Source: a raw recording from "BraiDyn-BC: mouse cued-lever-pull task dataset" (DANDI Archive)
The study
25 water-restricted, head-fixed mice learned over 15 sessions to pull a lever with the right forelimb within 1 s of a tone and hold it for water, while dorsal cortex was imaged. The collection was made to relate cortex-wide activity to movement and learning.

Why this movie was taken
One task recording of many, not chosen for content. Awake female VGluT1-Cre::Ai162 mouse, GCaMP6s in excitatory neurons, imaged through intact skull; population signal, not single cells. Olfactory bulbs top, visual cortex bottom, left hemisphere left. Left panel: blue-excited fluorescence. Right: blue minus violet dF/F against each pixel's 25th percentile in the clip, -4.8% (black) to +22.4% (white); some blood-flow signal may remain on vessels. 199 frames, 0.3 s apart (9 raw frames averaged), 0-59.4 s; scale not recorded. Tones: 3.9, 23.3, 45.5 s (successful pulls), 11.2 s (missed). Water: 4.8, 23.5, 45.8 s. Longer pulls: 4.7-5.8, 23.3-24.9, 33.3-35.1, 45.7-49.0 s; other shorter pulls occur without a tone. Main licking: 4.7-7.7, 23.4-27.1, 33.4-38.8, 45.8-49.1 s. The animal's body is not shown.

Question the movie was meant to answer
Does activity across dorsal cortex change around tones, lever pulls, licking and water, and if so where and when?

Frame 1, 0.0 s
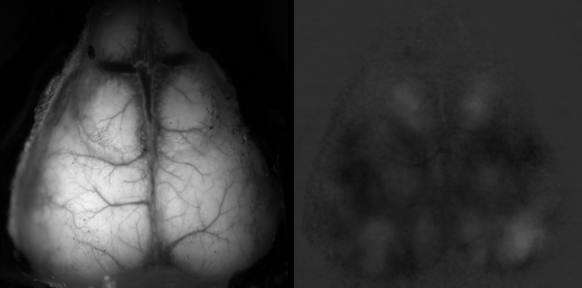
The dorsal cortex of this awake mouse is being viewed through intact skull, from the frontal motor areas behind the olfactory bulbs, through somatosensory cortex, to the visual areas at the back. Its excitatory neurons carry GCaMP6s, which brightens when spiking and synaptic input raise calcium, so each patch sums many cell bodies and much neuropil. The sensor decays over roughly a second, so brief firing is smeared in time. Surface veins and the midline sinus look dark because haemoglobin absorbs light.

In a trained animal, a tone must be turned into a right forelimb pull, driven mainly by left motor cortex, followed by licking and reward, which usually engage both hemispheres. The recording asks which areas join, and in what order.

Here, about 4 s before the first tone, the cortex is quiet but not uniform. Lateral sensorimotor cortex sits slightly below its own low reference on both sides, while paired frontal patches, probably secondary motor cortex, and a stronger patch in right posterolateral visual cortex are modestly active. The near-mirrored frontal pair fits spontaneous activity coordinated across the callosum; the visual asymmetry may reflect ongoing visual input or internal fluctuation. With no earlier frame, I cannot tell whether these patches are rising or fading.

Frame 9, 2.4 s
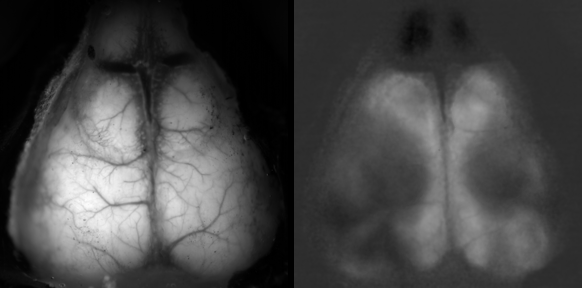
Before any tone, the cortex produces two spontaneous, bilateral waves of excitation along the midline. Medial frontal and retrosplenial cortex brighten together by 0.3 s, peak at 0.6 s and have largely faded by 1.5 s, so the frontal patches I could not judge earlier were rising. Smaller paired foci in probable barrel cortex flare with the peak. In other mice, stimulating frontal motor or barrel cortex moves the whiskers [PMC5798595], so whisking may accompany this wave, though it is unseen. The second wave begins along the midline and retrosplenial cortex at 1.8 s, eases as paired anterolateral frontal areas flare at 2.1 s, then fills medial frontal and retrosplenial cortex by 2.4 s with the anterolateral areas still bright. Central limb cortex stays comparatively low throughout.

This near-mirrored pattern fits callosal and long-range cortical links coupling the frontal and retrosplenial areas, perhaps with arousal fluctuations. Anterolateral frontal cortex contains a licking and mouth-movement field [PMC10255067], but no lick or pull is recorded and the body is nearly still, so a small facial movement or preparation could explain the flare.

The olfactory bulbs fall below reference, more on the left, and stay there; reduced bulb activity or a blood-volume change could cause this.

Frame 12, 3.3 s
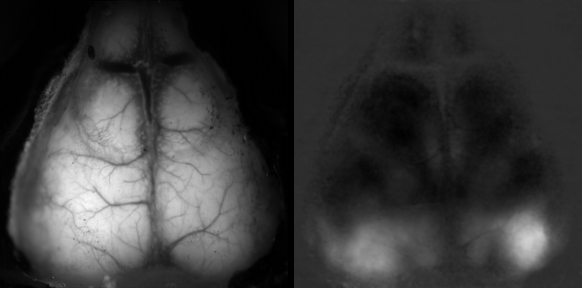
The cortex swaps a midline-dominated state for a visual one, still before the first tone at 3.9 s. Medial frontal and retrosplenial excitation drops sharply by 2.7 s, and by 3.3 s frontal motor and lateral somatosensory areas on both sides lie below reference. So rapid a fall, despite GCaMP6s's slow decay, suggests excitatory firing dropped abruptly, though residual blood absorption may deepen it.

Visual cortex rises as the front quiets: the right posterolateral focus strengthens from 2.7 s, the left follows at 3.0 s, and both are strong at 3.3 s, the right more focal and brighter. This bilateral build-up probably reflects shared thalamic or callosal drive, perhaps during quiet rest; an eye movement, blink or light change could also cause it. With no tone yet, it is not a cue response, and the low motor cortex gives no sign of pull preparation.

The olfactory bulbs return most of the way to reference, so their earlier dip was transient, not sustained.

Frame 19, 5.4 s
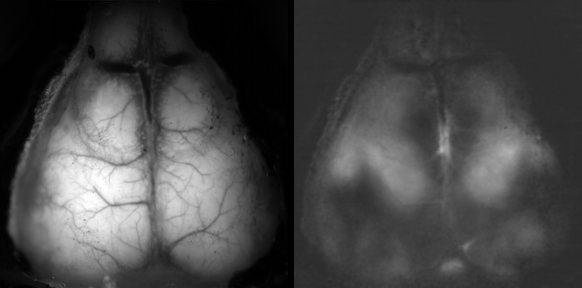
The cortex moves from the visual state through a midline wave into bilateral sensorimotor activation as the mouse pulls and licks. Visual excitation holds at 3.6 s, then drops by 3.9 s as medial frontal and retrosplenial cortex rise, staying strong at 4.2 s. The tone sounds at 3.9 s, but faint medial frontal brightening at 3.6 s and the similar earlier waves mean I cannot call this purely a cue response.

By 4.8 s, just after pull and licking begin, the midline wave has faded and paired oblique bands, probably limb sensorimotor cortex, emerge. They strengthen through 5.4 s with lateral, probably orofacial, patches, while neighbouring, likely barrel, cortex stays low. The near-symmetry despite a right-limb pull suggests licking, posture and bilateral feedback contribute; overlapping pull, water and licking cannot be separated.

The olfactory bulbs dip again, then recover by 5.4 s. Late brightening along the midline sinus probably reflects blood or brain movement, not neurons.

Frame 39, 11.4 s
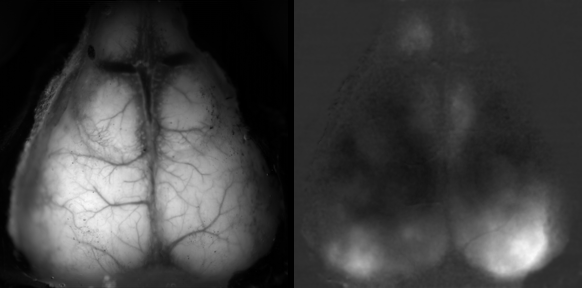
The cortex sustains its sensorimotor response beyond the pull and main licking, then returns to a visual-dominated state. The paired limb bands strengthen by 6.3 s, becoming brighter on the left, opposite the working forelimb, and outlast the pull by several seconds. They ease at 8.7 s, then strengthen again by 9.3-9.6 s, mainly on the left, around a brief second bout of licking at 8.7-9.1 s. Sensor decay cannot explain such a re-rise, so renewed mouth, limb or postural movement probably drives it. They fade by 10.5 s and are nearly gone at 11.4 s.

The olfactory bulbs brighten by 6.3 s, more on the left, and weaken only near the end, perhaps reflecting sniffing or blood-volume change. The midline-sinus signal fades after main licking and returns briefly with the second bout, supporting its movement or blood origin.

Visual activity begins by 10.8 s, before the 11.2 s tone, then becomes intense by 11.4 s, especially on the right, alongside modest medial frontal activity. The body is almost still. Low sensorimotor activity fits the missed pull but cannot explain it: a similar visual state preceded the successful trial. Any contribution of the tone to the final surge is unresolved.

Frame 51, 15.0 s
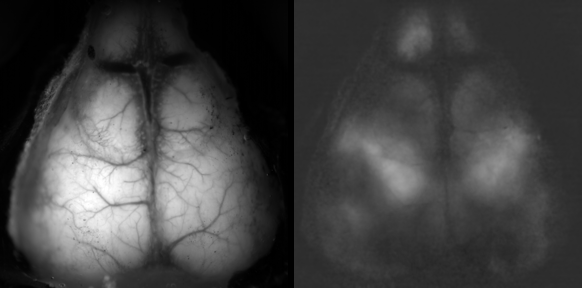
The cortex stays in its visual-dominated state throughout the missed trial, then passes through a midline wave into sensorimotor activation with a short pull. Limb and lateral sensorimotor areas sink further by 12.0 s, within the 1 s response window, so the tone evokes no visible motor-cortex activation. This fits the absent pull and perhaps low engagement, since the body hardly moves, though blood absorption may deepen the dip.

Visual excitation persists at 12.6 s and weakens from 13.2 s, first on the right, as medial frontal and retrosplenial cortex rise, leaving limb areas as paired low islands. Moderate excitation then spreads across most of the cortex at 13.8 s, limb areas included, and largely collapses by 14.4 s. The limb bands strengthen at 14.7 s, around a brief recorded pull at 14.5 s, and by 15.0 s are strong on both sides, sharper on the left.

This visual–midline–sensorimotor order resembles the first trial, but without a new tone, water or licking. It probably reflects a change in internal state that leads into a self-initiated pull; the cortex-wide wave comes about 0.7 s before it. The olfactory bulbs again dip slightly with the midline wave and rebound, suggesting shared arousal, breathing or blood-volume changes.

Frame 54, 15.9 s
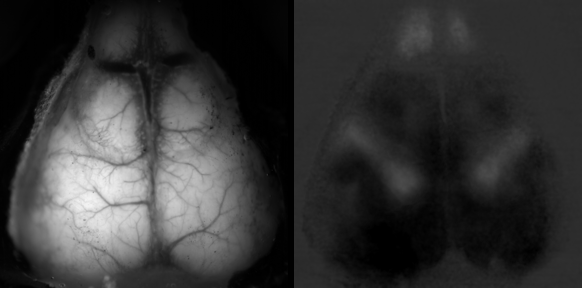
The sensorimotor activation passes its peak and contracts to a narrow core while excitation drops across the rest of dorsal cortex. The paired limb bands hold through 15.3 s, then weaken by 15.6 s. At 15.9 s they survive as thinner strips, strongest at their posteromedial ends, probably hindlimb or trunk cortex, so posture or whole-body movement may contribute as well as the forelimb.

Frontal, probable barrel and visual cortex slide below reference, with left visual cortex lowest. Outside the bands, activity may be suppressed or simply unsupported by input. The dip is so broad, and follows the widespread excitation at 13.8 s by about 2 s, that a delayed rise in blood volume, incompletely removed by the violet subtraction, could also deepen it.

The olfactory bulbs stay above reference and become more even as the left dims, so this decline is not shared by all the tissue. The midline sinus shows faintly only because the cortex beside it has darkened; it does not brighten as it does during licking.

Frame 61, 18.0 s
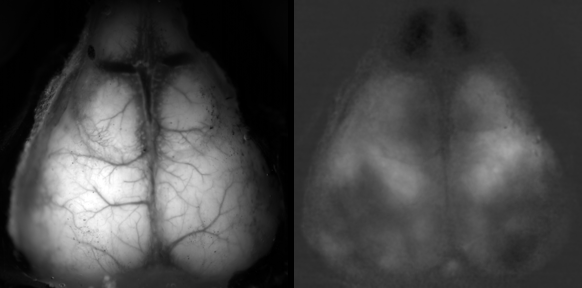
The cortex hands over from limb to probable whisker circuits, then re-engages limb cortex through another midline wave as the mouse pulls and licks. At 16.2 s the limb bands have largely collapsed while paired medial frontal patches and lateral, probable barrel cortex flare together, the barrel focus broader on the left. In other mice, barrel cortex innervates a frontal area whose stimulation protracts the whiskers [PMC5798595], so a whisker movement probably occurred. Both sites fade by 16.8-17.1 s.

Retrosplenial cortex then rises modestly, strengthening at 17.7 s with frontal cortex, before limb bands and anterolateral frontal areas brighten at 18.0 s, the right band broader. No tone or water is involved, but a self-initiated pull and licking run from 17.6 to 18.3 s, so the wave strengthens as movement starts and the limb response follows it by about 0.3 s.

Visual cortex stays low until 17.7 s, deepest in two sharply bounded patches at 17.4 s, which favours area-specific loss of activity over a purely global blood effect. Thus a visual phase need not precede the midline–sensorimotor sequence. The olfactory bulbs dip again, beginning before the broad wave.

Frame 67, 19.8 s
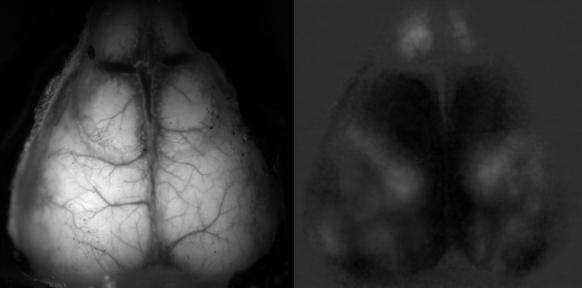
The cortex completes a second self-initiated pull-and-lick activation and then falls into a broad trough. Limb bands and anterolateral frontal cortex strengthen together at 18.3 s, as the pull and licking end, but frontal activity fades by 18.9 s while the limb bands reach their peak. Frontal circuits may help start or time the action, with somatosensory feedback, continuing body movement or held posture sustaining limb cortex; body movement is well above average over this period, fitting that reading. At 19.2 s, excitation also extends from the left band's medial end behind probable barrel cortex, perhaps into trunk or posterior parietal areas.

By 19.8 s only weak posteromedial limb cores remain, as at 15.9 s, while frontal and retrosplenial cortex lie far below reference. This trough again follows a midline wave by about 2 s, strengthening the case for delayed blood volume adding to reduced firing. The anterior sinus stands out only because neighbouring cortex darkens, so that sign need not mean movement.

The olfactory bulbs rebound by 18.6 s, more on the left, and stay above reference despite the cortical trough.

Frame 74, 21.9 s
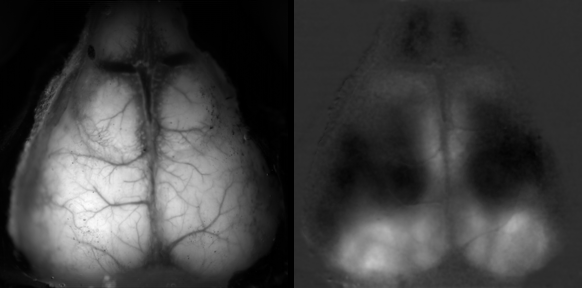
The cortex leaves its post-movement trough and returns to the visual-dominated state, 1.4 s before the next tone, so this is not a cue response. The limb cores fade by 20.4 s as a small left visual focus strengthens while right visual cortex is still low. Medial frontal and retrosplenial cortex recover from 20.4 s, form a modest midline wave at 21.0 s and dip at 21.3 s. Visual cortex on both sides then surges within 0.6 s, alongside a second midline rise, while limb and lateral sensorimotor cortex sink.

Here the midline wave leads into the visual state rather than into sensorimotor activation, so it probably marks a general change of internal state, not movement preparation alone. The early left focus also argues against a fixed right-hemisphere lead. Shared thalamic or callosal drive during quiet rest could explain the surge, but an eye movement or light change remains possible.

The olfactory bulbs fall below reference by 21.0 s, again with the midline wave.

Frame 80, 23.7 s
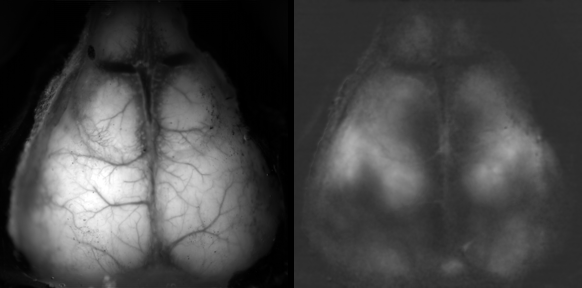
The cortex leaves its visual state and enters pull-and-lick sensorimotor activation, beginning around or just before the 23.3 s tone. Visual excitation peaks at 22.2 s, most intensely on the left, with midline and anterolateral frontal activity. It falls steeply by 22.8 s into weak, broad excitation that includes limb and barrel cortex, and most of this is gone by 23.1 s. The tone therefore did not trigger the switch; the midline activity ran alongside the visual state and faded with it, instead of forming a later, separate wave as in the first trial.

At 23.1 s a small left lateral focus appears, probably forelimb or orofacial cortex, with a weaker right partner. This could be preparation or early movement, although 0.3 s averaging may let the tone or pull into that frame. Pulling starts essentially at the tone, too soon for an ordinary cued reaction, so the mouse probably began it spontaneously or anticipated the tone.

Limb and lateral bands then strengthen on both sides through 23.7 s around low, likely barrel, cortex, as pull, water and licking overlap. The olfactory bulbs rebound by 23.1 s, and the sinus signal returns with licking.

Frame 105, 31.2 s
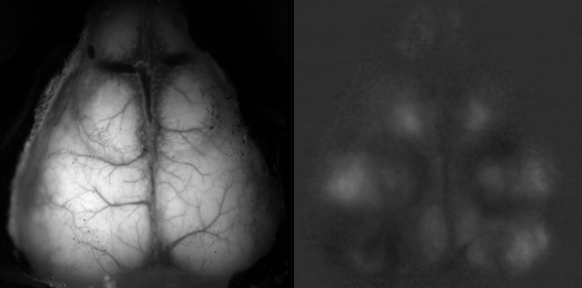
The cortex sustains the pull-and-lick response, renews it with a second short pull, then shifts to a probable whisker pattern. Limb bands are intense at 24.9 s as the first pull ends and ease by 26.1-26.7 s. They strengthen again from 27.0 s, around an uncued pull at 26.8-27.0 s, and stay intense to 28.2 s, after licking stops. The right band is then slightly the brighter, on the same side as the working forelimb, so bilateral movement or posture contributes as well as the pull; body movement is high at this time. The midline-sinus signal has gone by 27.3 s, again tracking licking.

Visual and barrel cortex join the active limb bands by 28.2 s. All of them strengthen again around another brief pull at 29.8 s, with left barrel cortex well filled in by 30.0 s. Visual and sensorimotor activity can therefore coexist; the earlier alternation is not obligatory mutual suppression.

By 31.2 s the bands have collapsed, leaving paired medial frontal and barrel foci, stronger on the left. This repeats the 16.2 s pattern, supporting a recurring whisker circuit, though whisking is unseen. The olfactory bulbs, bright through 30.0 s, fall almost to reference.

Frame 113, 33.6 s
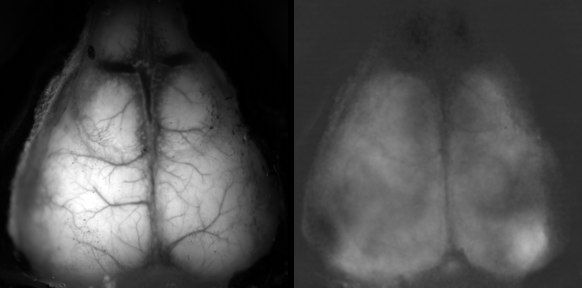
The cortex launches an uncued pull through a wave of excitation that starts in visual cortex, spreads along the midline and reaches limb cortex last. The probable whisker pattern persists at 31.5 s while visual cortex drops sharply on both sides. By 32.1 s the barrel foci are gone, and lateral somatosensory cortex sinks into a trough.

Narrow paired retrosplenial or medial visual strips and anterolateral frontal bands strengthen by 32.7 s, about 0.6 s before pulling. The frontal rise could be preparation for pulling or licking, though an unseen movement is possible. Visual cortex then surges on both sides at 33.0 s, just before the pull, and by 33.3 s midline and frontal cortex have joined around low limb islands, which largely fill by 33.6 s as the midline fades. This delay fits sensory feedback from the limb, but GCaMP6s's slow rise could hide earlier firing.

With no tone or water, the similar wave in the first trial need not be cue-driven either. The spreading surge suggests arousal, although an eye movement could start it and slight brain movement may contribute along vessels. The olfactory bulbs dip from 32.1 s, before the wave.

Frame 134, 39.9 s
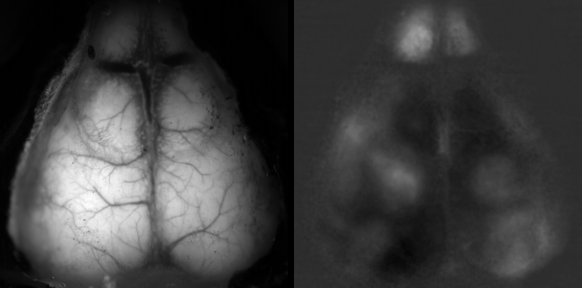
The cortex carries the uncued pull into a long sensorimotor activation, renewed by a second pull, which collapses soon after licking ends. Limb bands are strong on both sides at 34.8 s, alongside visual cortex, so the two again coexist. After the first pull ends at 35.1 s the right band shrinks and the left eases by 36.6 s. The left band then climbs from 37.5 s to its brightest at 37.8 s, as another uncued pull begins at 38.0 s, and stays high until 39.0 s while the right hardly changes. A rise confined to the hemisphere opposite the working limb, starting shortly before the lever moves, fits preparation and execution of that pull.

No water was delivered, so reward is not needed for this sustained response. Licking continues until 38.8 s and may contribute, especially to the left lateral, probably orofacial, patch. By 39.9 s only weak limb cores remain and medial frontal cortex lies below reference.

Visual cortex fades on both sides to below reference by 38.1-38.7 s. The right side alone flares briefly at 39.6 s and is already weaker at 39.9 s. The sinus signal is strongest during licking and fades afterwards. The olfactory bulbs rebound by 34.8 s and stay high, more on the left, despite the cortical collapse.

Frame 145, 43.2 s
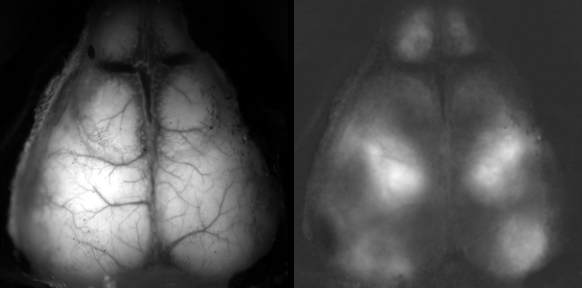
The cortex runs another midline-to-sensorimotor sequence around a brief uncued pull, with no tone or water. At 40.5 s visual cortex on both sides plunges into sharply bounded troughs while limb cores fade. The area-specific borders favour lost visual firing over a global blood change, though a blink or light change remains possible.

The midline brightens faintly at 40.8 s, and by 41.1 s, as a short pull occurs and licking follows, visual, retrosplenial and medial frontal cortex have surged together around low lateral somatosensory cortex, probably an arousal-like shift. The medial wave is gone by 42.0 s, when the left limb band is already strong and the right still weak. This left lead fits the right-forelimb pull. The right catches up only by 43.2 s, when both bands are intense, after a second touch of the lick spout at 42.7 s and a sharp rise in body movement, so bilateral movement or posture probably drives the later phase. Left barrel cortex stays low through 42.6 s, arguing against whisker drive.

Visual cortex stays active, especially on the right, again coexisting with limb activity. The olfactory bulbs dim with the wave and partly rebound.

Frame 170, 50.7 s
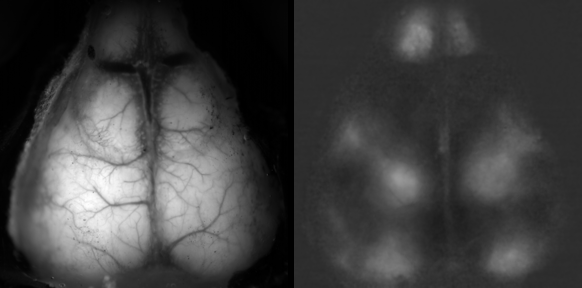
The cortex lets limb activity fade, passes through a brief visual surge, then mounts its third rewarded pull-and-lick response. The limb bands ease from 44.4 s. As they fade, visual cortex surges on both sides at 45.0-45.3 s, strongest on the right, then falls back by 45.6 s, around the tone, when the limb bands are almost gone. As in the other rewarded trials, visual excitation precedes the pull but is ending as the cue arrives.

Limb, lateral and anterolateral frontal cortex rise from 45.9 s, just after the pull begins, and are active on both sides at 46.8 s while visual cortex is low. The frontal and lateral parts weaken by 48.3 s although both behaviours continue, but the limb cores stay strong. Frontal drive may matter most early, with holding and sensory feedback sustaining limb cortex; adaptation is also possible.

Visual cortex, especially on the left, rejoins from 48.3 s while the mouse still pulls and licks, and peaks near 49.2 s as both end. The limb bands strengthen over the same time and the right area broadens by 49.5 s, with high body movement, suggesting a posture change. By 50.7 s limb activity weakens, and frontal and retrosplenial cortex sink, while paired visual patches persist. The olfactory bulbs fall toward reference near the tone, then rebound.

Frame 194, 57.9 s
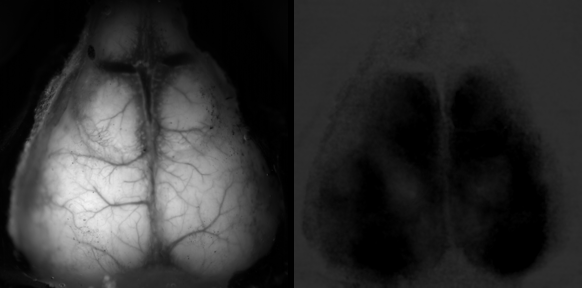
The cortex ends its post-reward limb activity, runs two more self-initiated movement sequences and drops into a deep trough. Limb bands strengthen by 51.3-51.9 s with a short uncued pull and licking at 51.0-51.4 s, alongside left barrel and right visual activity. By 53.1 s they have shrunk to weak cores beside paired medial frontal foci and a left barrel focus. After this probable whisker pattern, as at 16.2 and 31.2 s, a pull follows 1.4-2.1 s later, suggesting that whisking may accompany an arousal shift before movement; a similar flare at 0.6 s had no such sequel.

Here a medial frontal–retrosplenial wave grows from 53.4 s, is strong at 54.3-54.6 s and gives way to modest, cortex-wide excitation at 55.5 s as another pull with licking runs from 55.2 to 55.9 s. The limb bands peak at 56.1 s and alone remain by 56.7 s, stronger on the left, fitting that right-forelimb pull.

Faint medial frontal and left barrel foci reappear at 57.3 s. At 57.9 s nearly all dorsal cortex, limb cores included, is below reference, about 2.4 s after the broad excitation. Reduced firing plus delayed blood volume could explain this. The olfactory bulbs dip with the wave and rebound, but now fall back to reference, so their rebound does not always outlast the trough.

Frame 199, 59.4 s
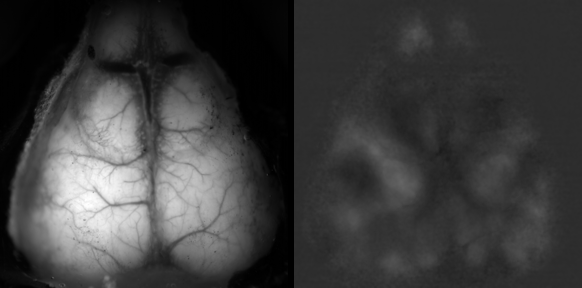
The cortex climbs out of its trough through one more midline-to-limb sequence into a self-initiated pull, with no tone, water or licking. Retrosplenial cortex recovers first, at 58.2 s, while anterior frontal cortex is still low. Medial frontal cortex joins by 58.5 s, and both fade by 58.8 s. This posterior lead argues against a frontal motor command starting the wave and favours an internal-state shift. The faint whisker-like foci at 57.3 s came 2 s before the pull, in keeping with the earlier sequences.

Limb cores emerge faintly at 59.1 s. By 59.4 s, just after a recorded pull at 59.3 s, the bands are clear and stronger on the left around low barrel cortex, fitting right-forelimb movement. Visual cortex leaves its sharply bounded trough for modest, patchy activity. The olfactory bulbs dip, mainly on the left, then rebound as limb cortex rises.

Across the clip, limb cortex engages around every recorded pull or is already active when one begins, and most of those pulls have no tone or reward. The missed tone evoked no visible motor-cortex activation. Much of the activity therefore probably follows movement and internal state rather than the tone itself.

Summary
Excitatory circuits of the dorsal cortex moved among recurring, largely bilateral states. In the visual state, posterior cortex was strongly active while lateral sensorimotor cortex fell below reference (3.3, 11.4–12.6, 21.9 s). In brief midline waves, medial frontal and retrosplenial cortex rose together, sometimes with much of the cortex (0.6, 2.4, 17.7, 33.3, 41.1, 54.3 s). Sensorimotor activation followed many of these waves, filling paired limb bands around low, probable barrel cortex.

Limb bands were engaged around all 13 recorded pulls: the three rewarded ones (from 4.8, 23.4 and 45.9 s) and ten without a tone, including brief ones (14.7, 18.0, 33.6, 41.4, 55.5, 59.4 s). They often outlasted the pull, probably through continued movement, posture and sensory feedback, and limb activity closely followed body movement across the clip (rank correlation 0.75). Broad troughs followed some wider waves by about 2 s (15.9, 19.8, 57.9 s), probably combining reduced firing with delayed blood volume. The states are not mutually exclusive, because visual and limb areas sometimes coexisted (28.2, 34.8 s).

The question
Partly answered. Activity clearly changes around pulls and licking: limb cortex rose on average by about 7% from half a second before to three quarters of a second after pull onset, with lateral, probably orofacial, cortex joining in longer bouts and anterolateral frontal cortex before or early in some (32.7, 46.2 s). Left limb cortex led or was stronger in some pulls (37.8, 41.7 s), as expected for a right-forelimb action, but most responses were bilateral. A tone-specific response is not shown. The missed tone evoked no visible motor-cortex activation (11.4–12.0 s), the second pull began with its tone, and midline waves and visual surges occurred without tones, as they also did in this mouse's resting session. Water cannot be separated from pulling and licking, and the uncued pulls show that neither tone nor water is required. Four tones, 0.3 s averaging, slow GCaMP6s and an unseen body limit the conclusions about order, and one session cannot show learning.

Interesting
First, visual surges preceded all four tones, but had faded around the successful ones (3.3–3.9, 22.2–22.8, 45.0–45.6 s) and persisted through the missed response window (11.4–12.6 s). A persistent surge could mark disengagement or quiet rest. Confidence is low: there is one miss here, and in an earlier session of this mouse some misses came without strong persistent visual activity. Comparing visual and limb activity with outcome, pupil size and eye video across many trials would test this.

Second, paired medial frontal and probable barrel foci appeared at 0.6, 16.2, 31.2, 53.1 and faintly at 57.3 s. All but the first were followed within 1.4–2.1 s by a pull. Whisking may accompany an arousal shift before movement. With frequent pulls and five cases, chance remains possible. Whisker and pupil video, and whisker trimming, would test it.

Third, the olfactory bulbs rose with limb activation, lagging it by about 0.3–0.6 s, and were often lowest around midline waves (21.0–23.1, 32.1–34.8 s). The link to limb activity also appears in two other recordings of this mouse and in another mouse; the dips with midline waves are less consistent. Changed sniffing, neuromodulation or blood flow could link them: in other mice, locomotion raises oxygenation in frontal cortex and the olfactory bulb, partly through breathing [PMC6893036]. Breathing records, separate violet traces and GFP-control mice would distinguish these.

